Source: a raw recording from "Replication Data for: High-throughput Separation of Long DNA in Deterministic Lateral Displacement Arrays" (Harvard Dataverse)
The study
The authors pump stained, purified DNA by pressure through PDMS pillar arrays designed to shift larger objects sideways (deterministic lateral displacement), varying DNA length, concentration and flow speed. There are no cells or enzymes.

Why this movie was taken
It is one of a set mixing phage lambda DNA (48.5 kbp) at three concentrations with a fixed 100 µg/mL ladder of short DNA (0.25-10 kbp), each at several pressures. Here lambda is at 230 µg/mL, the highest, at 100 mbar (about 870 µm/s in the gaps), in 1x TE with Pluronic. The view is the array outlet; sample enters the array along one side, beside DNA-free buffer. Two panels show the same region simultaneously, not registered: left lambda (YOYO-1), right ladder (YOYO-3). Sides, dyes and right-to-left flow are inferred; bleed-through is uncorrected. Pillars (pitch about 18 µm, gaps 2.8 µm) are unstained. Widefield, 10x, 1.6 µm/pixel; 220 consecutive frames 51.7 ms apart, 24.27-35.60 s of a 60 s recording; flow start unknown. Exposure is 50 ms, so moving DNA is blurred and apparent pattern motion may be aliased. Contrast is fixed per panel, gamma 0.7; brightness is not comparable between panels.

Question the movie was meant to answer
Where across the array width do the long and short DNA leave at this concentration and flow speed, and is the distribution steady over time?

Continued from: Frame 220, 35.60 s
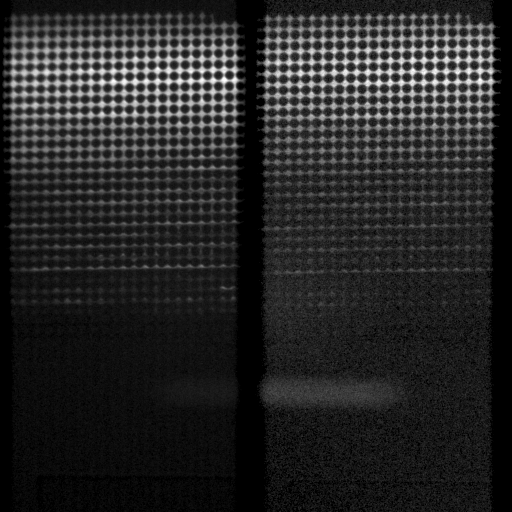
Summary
Pressure drives overlapping lambda coils and short ladder DNA through a pillar array in which larger objects should be bumped sideways. Lambda left in a dense band about six to nine lanes from the sample-side edge, fading into a streaky fringe that reached to about two lanes from the array's far edge. The band's peak wandered by up to about three lanes. Outward swings entered upstream near 24.6, 28.8, 30.4 and 32.7 s, with a weak one near 34.7 s, and were carried downstream. Some lasted over two seconds (24.6 s), others crossed as finite parcels (28.8-30.2 s). From about 32.7 s the stream also narrowed: its edge stepped back by a lane or two and intermediate lanes lost roughly 30% of their lambda. Dense lanes moved at about 250-350 µm/s, inner fringe lanes at about 450-490 µm/s, as extra viscosity in the crowded band would predict. Carried-in disturbances fit better than local mixing; whether irregular feed or elastic stress made them is unresolved.

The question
Mostly answered for lambda. It exits across nearly the whole array width, concentrated on the sample side, within a nearly fixed outer lane (24.27, 27.99, 35.60 s), but its internal distribution is not steady: compare the oblique band at 30.63 s, the straight edge at 33.69 s and the narrower stream at 35.60 s. The ladder panel follows every swing, but its signal is centred about 0.7 lane nearer the sample edge throughout, and is relatively strongest in the first few lanes. The short DNA is therefore probably displaced slightly less, with separation small. How far it extends is uncertain, because the panel repeats individual lambda streaks, which favours bleed-through. In a recording from the same set with 3.7 µg/mL lambda at 10 mbar, lambda leaves around the 22nd lane and the ladder near the fourth, with far steadier profiles. Crowding, faster flow or both have thus cost most of the separation here; because both changed, this comparison cannot say which.

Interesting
Outward swings recur at irregular intervals of about 1.6-4 s. Lambda waves from elastic stress are known in other pillar arrays, including ones that sort DNA [PMC10893274, PMC10603618], and could be the cause. I am confident that the swings recur, but not of the cause. Imaging inlet and outlet together with tracer beads, varying concentration at fixed pressure, would separate instability from feed fluctuations.

Fringe lambda travels in long trains confined to single lanes. The same lane was used at 28.56 and 30.63 s, but the 35.60 s train lies one lane nearer the sample side, so persistent preference is weak. The trains could be chains released together after catching on pillars; this is a guess. Sparsely labelled lambda and millisecond exposures would resolve individual chains.

About once a second a compact lambda trace travels along the lane just beyond the continuous field (29.05-29.95 and 31.65-32.8 s are clear); none was seen farther out. They may be clusters or unusually displaced chains. The nearly fixed limit could be the path of chains bumped at every pillar row, also a guess; single-molecule sizing would test this.

